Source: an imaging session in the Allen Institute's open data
# Visual cortex registers a picture that the mouse ignores

This mouse earned water by licking whenever one photograph was replaced by another. For seven of the eight photographs she was good at it, reporting 116 of 124 changes. When the remaining one appeared she usually ran on without licking, and reported only 2 of 19. Yet her primary visual cortex (V1) answered that picture with a burst of ordinary size, and its activity identified the picture every time.

The recording also shows how the burst is built. A thin band of fast neurons, probably the layer that receives the thalamus, follows pictures as they come and go. The neurons above it lose roughly half their activity when a picture repeats, and both groups take minutes to recover fully. All measurements below come from one session in one animal.

## The circuit and the experiment

Signals from the eye pass through the thalamus and enter V1 mainly in layer 4. That layer drives layers 2 and 3 above it, which project to other cortical areas. Layer 5, below, sends output to the rest of the brain.

The mouse, a seven-month-old female, carried the fast calcium indicator jGCaMP8s, concentrated in the cell bodies of excitatory and inhibitory neurons alike. Two-photon imaging followed 3,145 neurons about 11 times a second, in eight stacked planes 400 µm wide at nominal depths of 50 to 309 µm. "Activity" below means firing estimated from calcium, not counted spikes.

For an hour, a picture flashed for 250 ms every 750 ms, with grey in between, and 136 flashes were left out at random. It repeated until it was swapped for another; false licks postponed the swap. "Late repeats" are its fifth and later flashes. Five minutes of grey preceded and followed the task, and a short film ended the session. The mouse ran almost throughout the task, at a median of 20 cm/s, and typically licked about 0.37 s after a change.

The code was sparse, as is usual in V1. Repeated flashes of at least one picture reliably excited 65% of the neurons, and 63% of those answered only one or two pictures. Each picture recruited 11–25% of the population, and the strongest 5% of cells supplied 32–46% of its summed response. A single repeat lifted only 2.5% of cells clearly above the recording noise, and a change 4.9%. Many quiet cells simply needed other stimuli: 41% of those not excited by the repeated pictures followed the film reliably.

## 1. The ignored picture evokes an ordinary burst

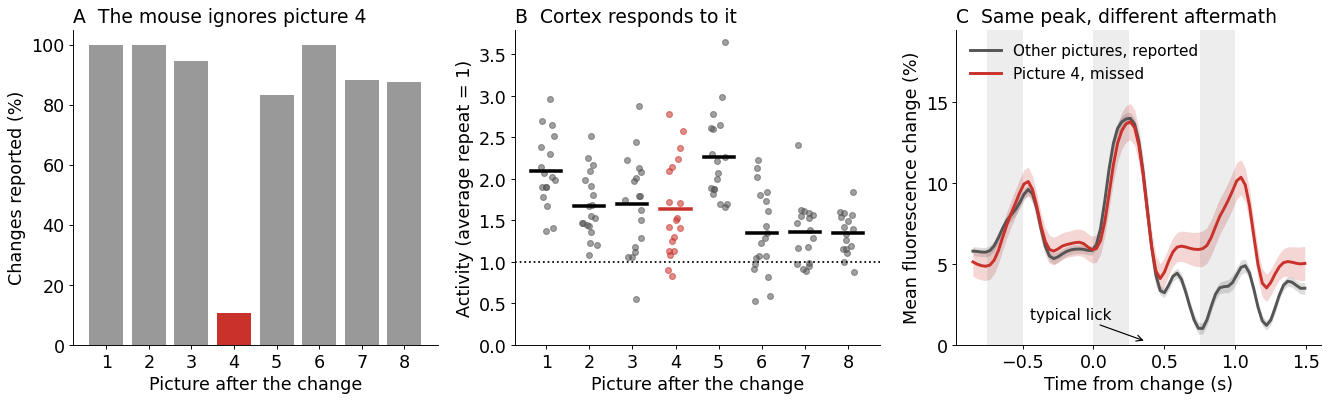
*A: Licks after changes to each picture. B: Population activity in the first 250 ms; dots are single changes. C: Mean fluorescence with its standard error. Shaded columns mark flashes.*

Call the ignored photograph picture 4. The mouse missed it early and late in the hour, and whichever picture preceded it. She averaged 21 cm/s both before and after it appeared, whereas she braked to about 10 cm/s for changes she reported. She even made fewer false licks while it repeated, on 7% of flashes against 25% for other pictures, so it stayed about half as long. She had not stopped working, because she reported 17 of the 19 changes away from it. Nor was she blind to it. Her running surged briefly by about 6 cm/s after its flashes, as after other pictures, but by only 1 cm/s after an omitted flash.

In the first 250 ms, before licking normally began, the neurons gave picture 4 some 97% of the activity they gave other changes (95% interval 81–115%). The figure was 86% for fluorescence, and 83% for activity in the upper four planes. Three pictures evoked less on average, and the mouse reported 92% of those. The pattern across cells identified picture 4 on all 19 occasions. It also marked the event as a change. A weighted sum of the cells, fitted on other trials and set to flag only 5% of repeats, flagged 14 of the 17 misses.

Picture 4 was not ordinary in every respect. Its fluorescence rise in the first 150 ms was only 60% of that for the other pictures. It also looked less like a typical change. A readout fitted only on other pictures caught 9 of its 19 appearances, against 75% for six of the rest. But picture 7 started just as slowly, and fared better or worse with that readout depending on the threshold. The mouse reported it 15 times out of 17, so neither weakness seems enough to explain the neglect.

This patch of V1 therefore held the information that the animal failed to use. The failure probably lies in how later circuits weight these cells, although she may have relied on a part of the visual field that was not imaged.

My guess is that familiarity matters. As I recall the Allen picture sets, pictures 4 and 7 (images 83 and 111) are the two that this set shares with a common training set. They also recruited the fewest cells here, 13% and 11%, though picture 8 was close at 14%. Mixing novel with familiar pictures is reported to alter both behaviour and the representation of the familiar ones (Nitzan and colleagues, Cell Reports, 2024). A mouse that licked for unfamiliarity would neglect an old picture. Her training history was not available, however, and picture 7 contradicts the simple version of this idea.

## 2. A thin band of neurons marks the start and end of a picture

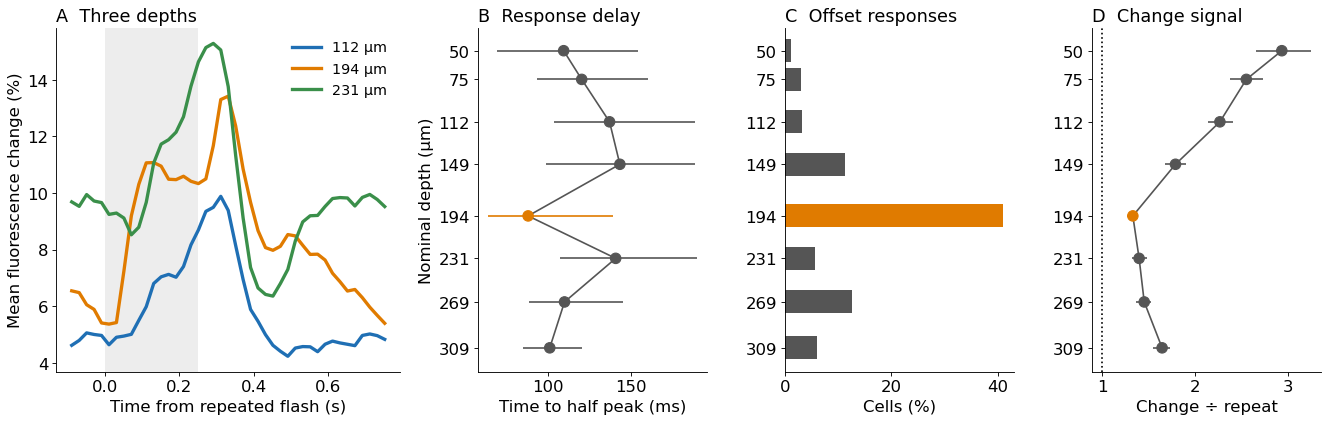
*A: Mean response to repeated flashes. B: Median delay of the calcium rise, with the middle half of cells. C: Cells excited when a picture ends. D: Activity at a change relative to late repeats, with 95% intervals.*

Neurons at 194 µm behaved unlike those only about 40 µm above or below. Responsive cells there reached half their peak a median of 88 ms after the picture appeared, against 144 ms in the plane above and 141 ms in the plane below. About a third got there within 75 ms, compared with 7–8% of their neighbours.

The same band signalled disappearance. Of its 544 cells, 41% gave a distinct response when a picture ended, reaching half height about 60 ms later. Only 11% did so in the plane above and 6% in the plane below. These offset responses were selective, with two thirds of the cells answering the end of just one or two pictures.

The band spanned the whole field, and it stood out among cells with equally large responses. The plane above was scanned at the same instant, so scan timing cannot explain the difference.

Directly beneath, at 231 µm, lived a slower population. It was the most active of any depth during the grey gaps, and at least one picture suppressed 47% of its cells. Deeper still, responses became quick again (101–110 ms) and cell bodies widened from about 10.5 to 12.5 µm.

Densely packed, fast cells lying above larger ones suggest layer 4 above layer 5. Direct thalamic input would explain both the speed and the offset responses, since the return to grey is itself a local brightening or darkening. The surprise is the depth, because layer 4 normally lies considerably deeper than 194 µm. The cortex may have been compressed under the window, or the depth scale may be off. The layer names are an inference; the sharp functional boundary is measured.

## 3. The upper layers signal change by damping repeats

In the fast band, a change evoked only 1.3 times the activity of a late repeat of the same picture. The ratio climbed with every step towards the surface, to 1.8, 2.3, 2.6 and finally 2.9 among the scattered cells at 50 µm, probably layer 1. Below the band it stayed between 1.4 and 1.7. High background activity dilutes the ratio at 231 µm, however: the rise in fluorescence above grey gave 2.6 there, against 1.6 in the band.

The upper neurons were about as loud as the band at a change. Mean fluorescence rose by 5–9% in the upper four planes and by 7.1% in the band. They were quieter on repeats, rising by 1–3% against 4.3%. Repeats reliably excited only 32% of cells at 75 µm, compared with 79% in the band. Responsiveness is known to increase with depth in mouse V1 (eNeuro, 2020; PMC7092962). Here much of that difference depended on whether the picture had just been seen.

Licking and reward do not produce the gradient, because missed changes showed it too (1.5 in the band, 2.8 at the top). Nor is it a by-product of small signals. Among cells with equally weak responses to repeats, the ratio was about 1.4 in the band and 3.1 at 75 µm.

Overall, 39% of neurons responded more to changes than to repeats, where 1% would by chance, and 5% responded less. They were mostly not general change detectors. A cell's favourite picture accounted for 52% of its extra activity on independent trials, against 12.5% if all pictures counted equally.

The probable mechanism is adaptation that accumulates from stage to stage. If synapses weaken with use, a fresh picture arrives through rested synapses and wins a larger response, with no explicit comparison needed. Earlier work on this task supports adaptation as its short-term memory (PLoS Computational Biology, 2021; PMC8480767). These data suggest that much of the effect arises between the input layer and the layers above.

## 4. A picture leaves a trace that lasts for minutes

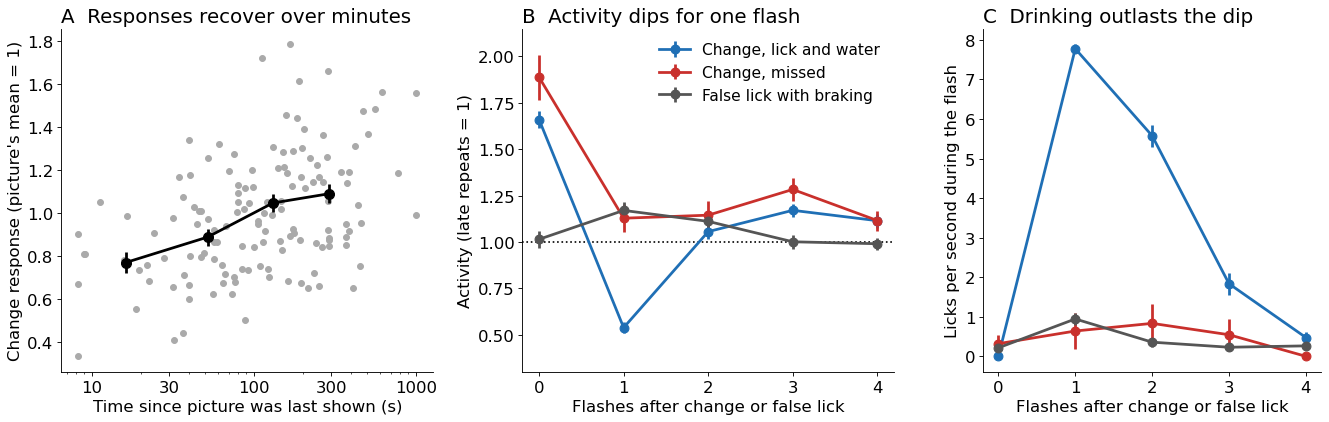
*A: Each dot is one change; black points are group means with standard errors. B, C: Population activity and licking on successive flashes, discussed in the next section.*

The neurons remembered more than the previous flash. A picture that returned within 30 s evoked 0.78 of its average change response. After 30–80 s it evoked 0.89, after 80–200 s 1.04, and after longer absences 1.09 (rank correlation 0.38 over 136 changes). First appearances in the session evoked 1.26, though there were only seven. The trace was already present in the fast band, which recovered from 0.83 to 1.10. The upper four planes went from 0.70 to 1.10, which was not reliably steeper.

This was not a general swing in alertness. Responses to the outgoing picture showed no such trend, and the effect survived allowing for speed, time since reward and time in the session. Three of the eight pictures showed little of it, however.

The preceding picture mattered too. A neuron responded about 12% less to a change if the outgoing picture was one that also excited it; shuffled sequences gave differences within about 5%. The cost was 19% in the fast band. In the upper planes it was only 10%, whereas repeating the same picture removed about half of their response or more.

Simple fatigue of the cell would spread across pictures, so this weak transfer points to adaptation of particular inputs. That argument is not conclusive, because the outgoing picture may have driven the cell less strongly. Recovery over minutes implies a slow process alongside the fast one, perhaps a lingering synaptic depression or picture-specific inhibition. Either way, the burst loosely reflects how long a picture has been away.

## 5. Activity halves briefly as drinking begins

The flash after a reported change arrived as the mouse began to drink. It evoked just 0.54 of the usual activity for a late repeat (108 trials). Activity in the grey gap before it had already fallen to 0.46 of normal, so the dip was not confined to the visual response. It reached every depth, with values from 0.50 to 0.71. About 40% of neurons were reliably less active and under 3% more active.

This could be mistaken for strong adaptation to the second showing, but the misses argue otherwise. After 25 missed changes the burst was at least as large, and the next flash evoked 1.12. That held both for picture 4 (1.10) and for the eight other misses (1.18).

Braking does not explain it either. Running raised activity 1.4- to 1.9-fold during the film, but slow running in the task cost picture-driven cells only about a tenth of their activity. When the mouse licked in error and slowed just as much, without getting water, the next flash evoked 1.19.

Nor did the dip last as long as the drinking. One flash later, activity was back at 1.04, although she was still licking on 88% of trials. The dip therefore goes with the arrival of water or the vigorous start of licking, which cannot be separated here.

Electrical recordings in this task also find that reward-related modulation in V1 is mostly suppressive (Frontiers in Behavioral Neuroscience, 2026; PMC13752079). A brief wave of inhibition or neuromodulation could be responsible. So could a squint or eye movement, and no eye measurements were available. Even the earliest response of the fastest cells fell, to 0.71, which keeps that possibility alive.

## 6. Cells that answer a missing flash also answer lasting grey

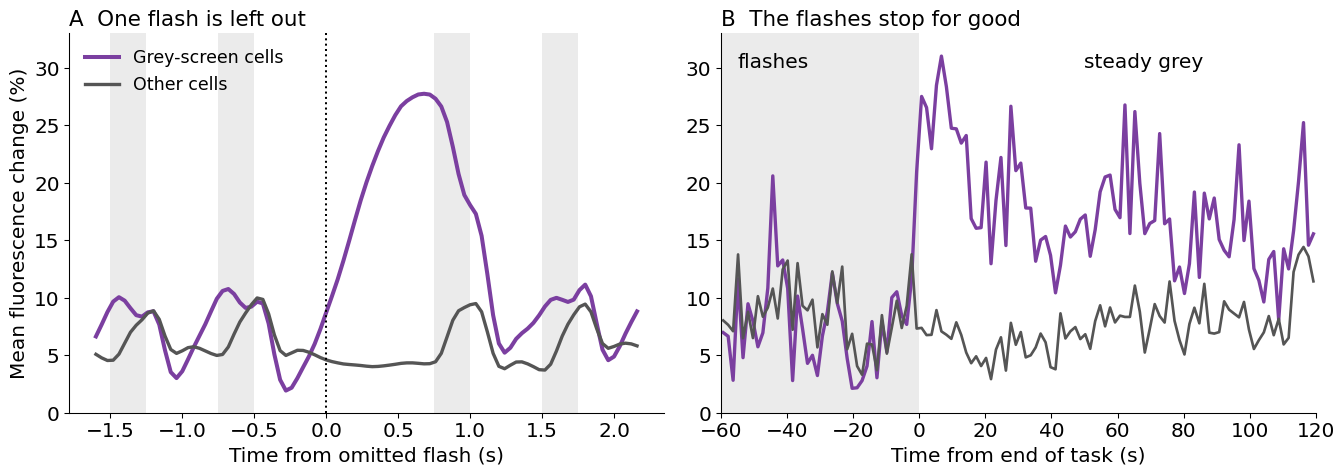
*A: Cells chosen on half of the omissions, shown on the other half. B: Omission-responsive cells at the single moment when the task ended.*

When a flash was left out, 332 neurons (11%) climbed through the gap. They made up 7–15% of every plane. On independent trials such cells reached about three times their average task activity, and the size of the climb was unrelated to running speed.

They did not wait for the omission. Their activity hit a trough after each picture and began rising about a quarter of a second before the next was due. Normally the next picture cut the rise short. When none came, the rise continued smoothly through the expected moment. Spike recordings in this task show the same uninterrupted ramp (Science Advances, 2025; PMC12094227).

The end of the task provided a further test. A signal of one violated prediction should be brief. Instead these cells held 2.7 times their task activity for the first 15 s of grey, more than in any equally long stretch of the task. Other neurons stayed at 0.97. In the second minute of grey, the ramping cells were still at 1.8 times their task level.

The simplest reading is that pictures hold these cells down and grey releases them. In the grey before the task they were only at their task level, but the recording was dimmer then and other neurons stood at 0.7. Relative to those, the ramping cells were raised 1.4-fold before the task and 1.6-fold in the second minute after it. Only the initial surge suggests an added rebound or change in arousal. Inhibitory VIP neurons are known to ramp during omissions (eLife, 2020; PMC7043888). They are only a few percent of cortical neurons, so this group very probably includes other types, which the indicator cannot distinguish.

## 7. Most false licks have no change signal behind them

The mouse licked on 24% of late repeats when she was not already licking. If these errors were false perceptions arising in this patch of V1, the neurons should have produced something like a change response. They seldom did. The readout that flagged 96% of the reported changes to other pictures flagged only 9% of the flashes that drew false licks, compared with 3% of those she let pass.

The link was weak. The readout ranked a false-lick flash above a correctly ignored one 61% of the time, where 50% is chance, and only 52% when it used fluorescence. Total activity did no better than chance (48%). Because the mouse began to brake before she licked, even this small signal could reflect movement.

Omissions gave the clearest sign of a sensory contribution. After the longer gap, the returning picture evoked 8–36% more activity, depending on depth, and crossed the change threshold 28% of the time. The mouse licked at 50% of these returns, twice her usual rate, but at only 12% of the omissions themselves. Partial recovery from adaptation probably makes an old picture look somewhat changed.

## What the session suggests

This piece of V1 appears to turn a fast account of what is on the screen into a picture-specific account of what has not been seen lately. The upper layers damp repeats most strongly, while a trace lasting minutes is already present in the fast band. The result is enough to solve the task, but the mouse did not simply obey it. She often licked when the signal was absent, and for one picture she withheld her lick when it was plainly there.

